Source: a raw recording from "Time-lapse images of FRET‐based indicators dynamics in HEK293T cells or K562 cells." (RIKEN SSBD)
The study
Clustered protocadherins are cell-surface adhesion proteins involved in neuronal self-recognition. The dataset tests FRET indicators of protocadherin binding between cells, comparing original with optimized linkers and matched with mismatched protocadherin pairs.

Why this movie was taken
It is one of several recordings of the matched γB2/γB2 pair with optimized linkers. Two separately transfected live human HEK293T populations were mixed and imaged 24 h later: one expresses mouse protocadherin γB2 with donor mTurquoise2 in EC1, the other γB2 with acceptor Venus in EC5; both lack the intracellular domain. Top panel, cyan: donor (405 nm excitation). Bottom, yellow: acceptor excited directly at 515 nm, not a FRET channel. Both show the same 27.6 x 7.2 µm field at a cell-cell contact. Single confocal plane, 60x; 60 frames about 1.03 s apart, 0 to 60.9 s. Between frames 10 (9.3 s) and 11 (10.4 s), a brief 515 nm pulse was aimed at an undrawn 2.8 µm circle centred in each panel to bleach Venus. Lightly smoothed, 0.046 µm per displayed pixel, fixed contrast, no drift or fading correction; the brightest donor pixels saturate. Temperature unknown.

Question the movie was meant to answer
Does donor or acceptor signal at the contact change after the pulse, inside or outside the targeted circle, and how does each behave over the following minute?

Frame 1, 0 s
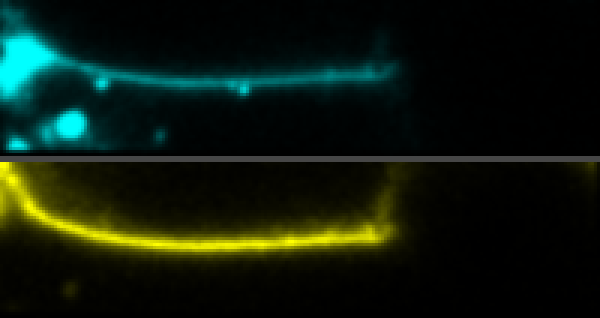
Two HEK293T cells are adhering through γB2 protocadherin, each supplying one half of a FRET pair. In related protocadherins, EC1-EC4 domains bind antiparallel across the gap between cells, and cis contacts near the membrane can link these pairs into a zipper-like lattice. That geometry should bring mTurquoise2 in EC1 close to Venus in the partner's EC5, so bound donor passes energy to Venus and is dimmed. Bleaching Venus should release that quenching and brighten the donor locally; any later refilling would report how freely the proteins exchange.

Before the pulse, the junction is already assembled: both proteins follow the same thin, curved contact, roughly 16 µm long. Venus is much stronger there than on the fainter membrane turning away at the contact's end. Since only one cell makes Venus, this suggests trapping by trans binding, although membrane tilt could contribute. The acceptor cell probably lies on the side toward which that free membrane turns, and the donor cell on the other, where mTurquoise2 puncta look like secretory or endocytic compartments. The saturated donor mass at one end is probably an intracellular or folded-membrane pool. Overlap alone does not prove FRET; the donor's response to bleaching will test it.

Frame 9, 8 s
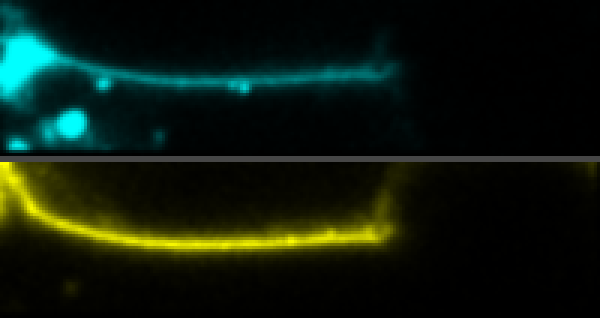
The adhesion is holding steady over these 8 s: the contact keeps its length and curvature, and neither mTurquoise2 nor Venus changes locally along it. Venus dims by only about 5% overall, probably from imaging itself, so this is a usable baseline for the pulse. Steady brightness does not mean the γB2 molecules are fixed, because balanced binding, unbinding and diffusion would look the same. Bleaching can expose that exchange.

The donor puncta barely move, including the two beside the contact, so they are probably tethered or docked rather than travelling along microtubules. At the contact's end a very faint donor-labelled membrane turns away opposite to the Venus-labelled edge, supporting the earlier placement of the two cells. A second, brighter donor branch climbs about 2 µm up the acceptor cell's flank and then stops while Venus continues, so the donor cell probably reaches around the corner and the first part of that edge may not be free membrane. The largest donor punctum also has a weak Venus-channel counterpart. This could be acceptor taken up from the neighbour, or simply lysosomal autofluorescence; the movie cannot yet distinguish them.

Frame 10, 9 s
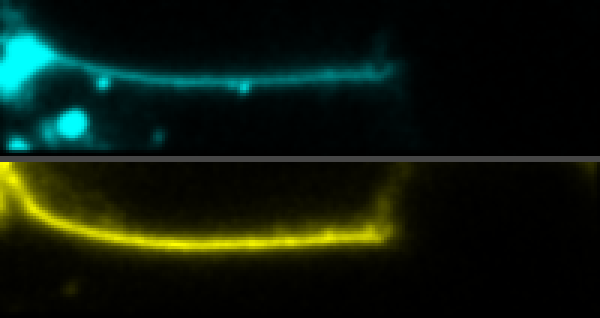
The contact is unchanged in this last frame before the pulse. γB2 still lines the same curve in both channels, with no local gain in mTurquoise2 or loss of Venus, so any step in the next frame can be judged against a stable junction.

The acceptor cell also shows a faint Venus haze just inside its side of the contact, strongest where the junction curves toward the large donor mass. This could be γB2-Venus in the secretory pathway or contact membrane sloping through the focal plane. If it is intracellular, that pool is unlikely to refill a bleached patch much within a minute, since delivery to the surface usually takes longer. Early refilling would then more likely come from γB2 diffusing along the membrane.

In the donor cell the puncta stay in place, including the bright one at mid-contact with its dimmer partner, so no vesicle movement or fusion needs explaining here.

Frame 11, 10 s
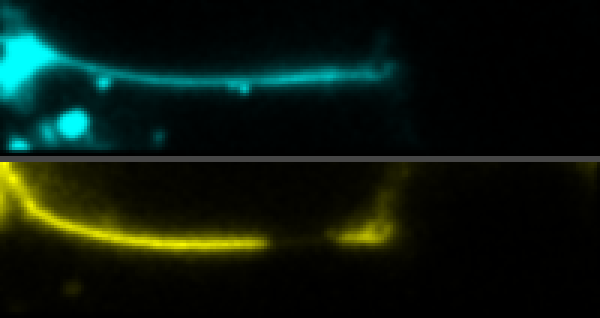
The pulse has destroyed about 90% of the Venus in one stretch of the junction, and mTurquoise2 brightens by roughly 60% along that same stretch. The Venus gap is about 3.6 µm long at half depth, slightly wider than the target, with only a faint trace left. Donor signal changes by only a few per cent elsewhere on the contact. New donor protein is unlikely to arrive so locally within a second, so the best explanation is that donors lost their energy acceptor, which would put the apparent transfer efficiency near 38% averaged over all donors there. Because the two labels come from different cells, this supports γB2 binding across the gap. Bleached Venus can sometimes turn into a cyan-emitting product, which the mismatched pair would help exclude; direct activation of cyan proteins by yellow-excitation light has been about 10-15% for CFP (PMC3072413), too little to explain this step alone.

The contact keeps its shape, so the adhesion itself appears intact. Venus also dims by about 15% toward the contact's end, and over the last micrometre or so on the mid-contact side, perhaps from stray pulse light. The gap's mid-contact edge is still steep, so little γB2 has mixed across it yet.

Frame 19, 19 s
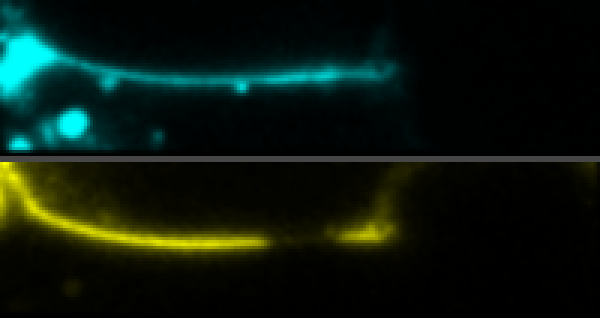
ΓB2-Venus is barely exchanging along the junction: nine seconds after the pulse the Venus gap has not clearly refilled, and its mid-contact edge is as steep as before. As a rough guide, a freely diffusing membrane protein (about 0.1 µm²/s) would spread over a micrometre in this time and blur that edge. These constructs lack the intracellular domain, so direct cytoskeletal anchoring through it cannot hold them. Trans binding, probably reinforced by a cis-linked lattice, is the likelier trap; the relative γB4 forms an ordered zigzag array at HEK-cell contacts only when that domain is removed (PMC11830823).

mTurquoise2 stays brighter along the same stretch, as expected if its donors remain paired with bleached partners and few intact acceptors arrive. A stable cyan photoproduct would also persist, so this does not exclude that alternative.

In the donor cell, the punctum nearest the large donor mass dims by about a quarter and shifts about 0.3 µm along the contact between 13 and 17 s. A docked vesicle creeping or tilting out of focus would explain this. At mid-contact the dimmer of the paired puncta fades from about 14 s, leaving one compact spot, again without visible fusion. The other large puncta stay put.

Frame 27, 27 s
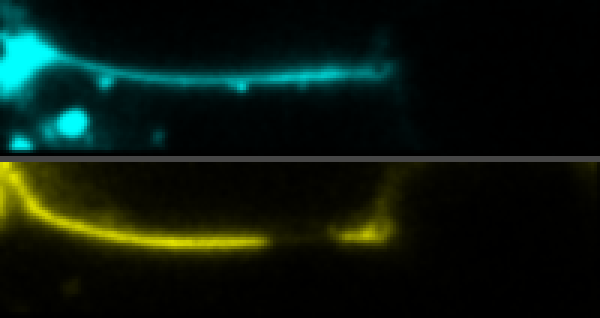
The donor cell is now moving a small mTurquoise2-labelled vesicle beside the junction, while γB2-Venus in the junction stays nearly fixed. The vesicle emerges just inside the contact's far end at about 20 s, comes up against the contact, and runs along it to reach the middle of the bleached stretch at 27 s. It covers about 3.6 µm in 7 s, averaging 0.5 µm/s with a slow spell at 22-23 s and a fastest step near 0.9 µm/s. That is within reach of motor-driven transport, most likely along microtubules, though slower than the 1.2-1.7 µm/s runs of secretory vesicles in HeLa cells (PMC7710357). So not all donor compartments are tethered like the larger ones. The vesicle has no visible Venus counterpart, so it is probably donor-cell traffic rather than a complex pulled from the neighbour. Nothing shows it fusing.

Seventeen seconds after the pulse, the Venus gap has gained at most a trace of signal and keeps its steep mid-contact edge, strengthening the case for trapped γB2-Venus. mTurquoise2 remains brighter there, consistent with donors still lacking intact acceptors.

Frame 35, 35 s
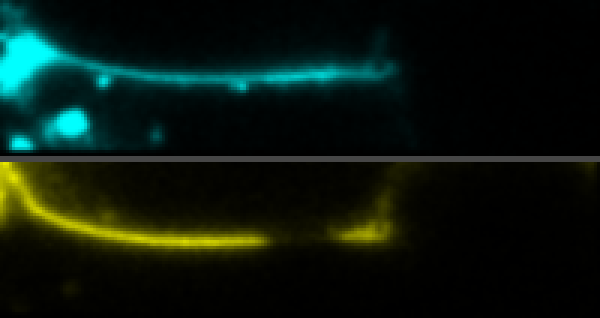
The junction still holds γB2-Venus almost in place. Twenty-five seconds after the pulse, the bleached stretch has gained no clear Venus signal and its mid-contact edge has not moved. Acceptor membrane continuing past the junction's far end has not visibly refilled it from that side either. mTurquoise2 is now about 70% above its pre-pulse level there. Outside, Venus has dimmed by about 15% since the pulse period, probably from imaging, while donor has crept up by nearly 10%, as expected if gradual acceptor loss frees donors there too. A similar small early climb inside the gap suggests focus or donor activation also contributes.

In the donor cell, the travelling vesicle has stopped rather than vanished: it sits under the middle of the bleached stretch from 28 s, as a faint bump. It is probably paused or docked, and without local spread of label, fusion cannot be inferred. The punctum nearest the large donor mass has returned to its starting place and regained its brightness by about 33 s, so its earlier dimming was a temporary tilt or focus change rather than release. The dimmer partner at mid-contact is visible again from about 28 s.

The acceptor cell keeps a faint Venus spot just inside its side of the contact, suggesting that part of its haze is a stationary internal compartment.

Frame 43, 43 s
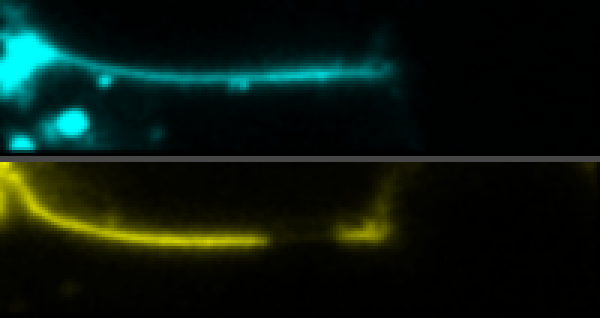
ΓB2-Venus remains locked in place. Thirty-three seconds after the pulse, the bleached stretch has only a faint trace of Venus, and neither edge has advanced inward. The mid-contact edge has kept both its position and its steepness to within a few hundredths of a micrometre, so effective diffusion is probably no more than about 0.0003 µm²/s, several hundred times slower than a free membrane protein. The lack of an obvious early, partial refill also suggests that few acceptors in this contact are unbound and mobile. At the far edge, a small knob carrying both labels on the acceptor side of the contact begins sliding toward the contact's end from about 38 s, moving roughly half a micrometre. This looks like a fold of paired membrane, or a vesicle against it, shifting as a unit, not single molecules spreading into the gap.

mTurquoise2 inside the stretch holds level. This refines my earlier reading: persistent brightness shows that intact acceptors are not returning, but not that the same donors remain bound. Donors could swap among bleached partners and still be unquenched, so the movie does not measure donor mobility.

In the donor cell, the vesicle under the bleached stretch creeps slightly toward mid-contact and is lost by about 40 s. The large puncta hold their positions, while the faint isolated one weakens, probably by drifting out of focus. No fusion is evident.

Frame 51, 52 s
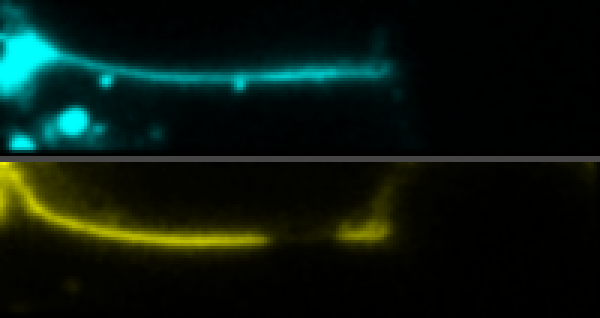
The donor cell is remodelling its internal compartments while γB2-Venus in the junction stays put. From about 46 s a small mTurquoise2-labelled bump appears on the largest round punctum, on the side facing mid-contact, and by 52 s it is a separate spot about 1.2 µm from the punctum's centre. This could be a carrier budding from an endosome or lysosome, but a neighbouring vesicle sliding out from behind it would look the same. It creeps at roughly 0.1 µm/s or less, far slower than the earlier transported vesicle.

The pair beside mid-contact becomes one compact spot from about 47 s. The same pair already looked single for about 10 s shortly after the pulse and then separated again, so the two vesicles most likely align, or one leaves focus, reversibly; fusion is not needed to explain it.

Forty-two seconds after the pulse, the Venus gap remains dark and mTurquoise2 still brighter there. The acceptor cell is not visibly resupplying intact Venus, either along its membrane or from inside. The co-labelled knob at the gap's far edge finishes its slide, about 0.6 µm in all, by about 45 s and then nearly stops.

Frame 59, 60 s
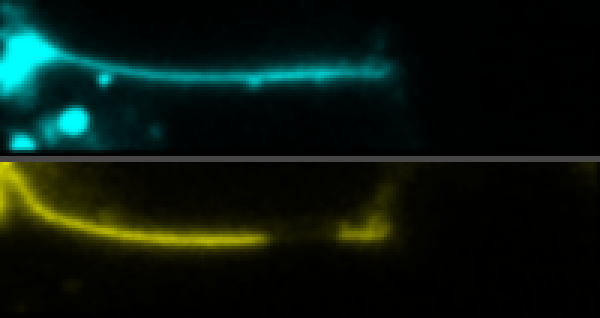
Fifty seconds after the pulse, the junction still holds γB2-Venus almost fixed. The Venus gap keeps both edges and only a faint trace inside, while mTurquoise2 stays about 70% brighter along it. Outside, the two labels part ways: Venus has lost about a quarter of its pre-pulse signal, probably to imaging, but donor has risen by about 15%. That is close to what slow loss of acceptors should release if the transfer efficiency is near 38%, so the untargeted contact seems to repeat the pulse experiment in slow motion, though focus or donor activation may add to it. The movie therefore ends supporting trans-bound FRET with a largely immobile acceptor pool; a mismatched control would still be needed to exclude a Venus photoproduct.

The donor cell's vesicles remain mobile. The spot beside the largest punctum travels further away, toward the contact, at about 0.2 µm/s, broadening and nearly vanishing by 60 s. This strengthens separation of a distinct vesicle over mere unmasking, and it probably leaves focus.

At mid-contact, the compact punctum dims abruptly between 55 and 56 s, and a weaker spot then creeps along the contact toward the gap at about 0.15-0.2 µm/s. The simplest reading is one vesicle released from its docking place and partly leaving focus, though a second could have been unmasked. Fusion remains unproven: donor signal does not visibly spread, and acid-tolerant mTurquoise2 need not flash on release.

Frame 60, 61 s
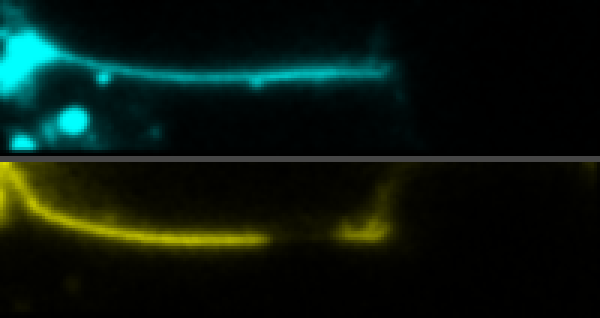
The junction is unchanged over this last second, so γB2-Venus ends the movie still held in place about 51 s after the pulse. The Venus gap keeps both edges, with only a faint trace inside, and mTurquoise2 remains brighter along that stretch. This tests only the Venus-tagged γB2 of the acceptor cell, because the donor was not bleached.

Low mobility also need not mean that each trans bond lasts a minute. Soluble γB2 ectodomains pair with only about 22 µM affinity (PMC5106212), so single bonds could break and re-form locally while neighbouring cis and trans contacts, probably a lattice, keep the molecules from drifting away.

In the donor cell, the small punctum at mid-contact is still creeping toward the bleached stretch, by about 0.1 µm in this second, and has reached its edge. The punctum nearest the large donor mass and the largest punctum stay put. The vesicle that left the largest punctum is now at most a faint haze, so its fate stays unknown.

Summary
ΓB2 protocadherins on two HEK293T cells bind across a junction, which should bring donor-cell mTurquoise2 close enough to acceptor-cell Venus to be quenched by FRET. From 0 to 9 s the adhesion is stable, with both proteins lining the same contact, roughly 16 µm long. At 10 s, just after the pulse, about 90% of Venus is gone from a stretch of about 3.6 µm and mTurquoise2 is about 60% brighter along it, as expected if bound donors lost their energy acceptors. The contact keeps its shape, so the adhesion appears intact.

Through 61 s the Venus gap shows no clear refilling and its mid-contact edge neither moves nor blurs, so γB2-Venus hardly moves along the membrane. A trans-bound, probably cis-linked, lattice could hold it without the intracellular domain. Donor mobility was not tested. Meanwhile the donor cell's compartments stay active: a small vesicle runs beside the contact at 20-27 s, pauses under the bleached stretch and is lost by about 40 s; a spot separates from the largest punctum at about 46-52 s; and a docked punctum at mid-contact dims at 55 s and creeps toward the gap.

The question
Yes: both signals change locally. Comparing 9 s with 10 s, Venus falls to about a tenth inside the target while mTurquoise2 rises about 60%, an apparent transfer efficiency near 38%. Outside, donor shows no comparable step; Venus persists, though it dims by about 15% toward the contact's free end, perhaps from stray pulse light. At 19, 27, 35, 43, 52 and 61 s, Venus has not clearly recovered and donor stays about 70% above its starting level inside. Outside, Venus fades by about a quarter, probably from imaging, while donor climbs gradually by about 15%, consistent with slow dequenching, though focus or donor activation may contribute.

The movie answers what changed clearly, but why only partly. FRET between trans-bound γB2 is the best explanation. In two sister recordings with the original linkers, a similar 90% Venus loss raised donor by only about 16-20%, and in two others with optimized linkers by about 24% and 39%. This argues against a fixed photoproduct effect, but donor and acceptor levels differ between cells, so mismatched-pair and Venus-only controls are still needed.

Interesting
1. γB2-Venus is nearly immobile at the junction without its intracellular domain (10-61 s). Extracellular trans and cis contacts may trap it; γB4 lacking this domain forms ordered zigzag arrays at HEK-cell contacts (PMC11830823). I am confident about the lack of refilling, moderately about the cause. Bleaching Venus on free membrane, and in cis-interface mutants, would test this; bleaching mTurquoise2 would test the donor side.

2. The donor cell's largest punctum has a weak Venus-channel counterpart, visible from 0 s. The donor cell may have swallowed γB2-Venus from its neighbour while remodelling the contact. Confidence is low, because lysosomal autofluorescence, or spill-over from a punctum that saturates the donor channel, could look the same. Untransfected partners, Venus spectra and a lysosome marker would distinguish these.

3. A spot separates from that punctum at about 46-52 s and moves toward the contact. It could be a recycling carrier returning γB2 to the membrane. I am fairly confident that it separates, but not that it budded or fused. Fast volumetric imaging with Rab11 and Rab7 markers, plus a pH-sensitive γB2 tag, would show its origin and fate.

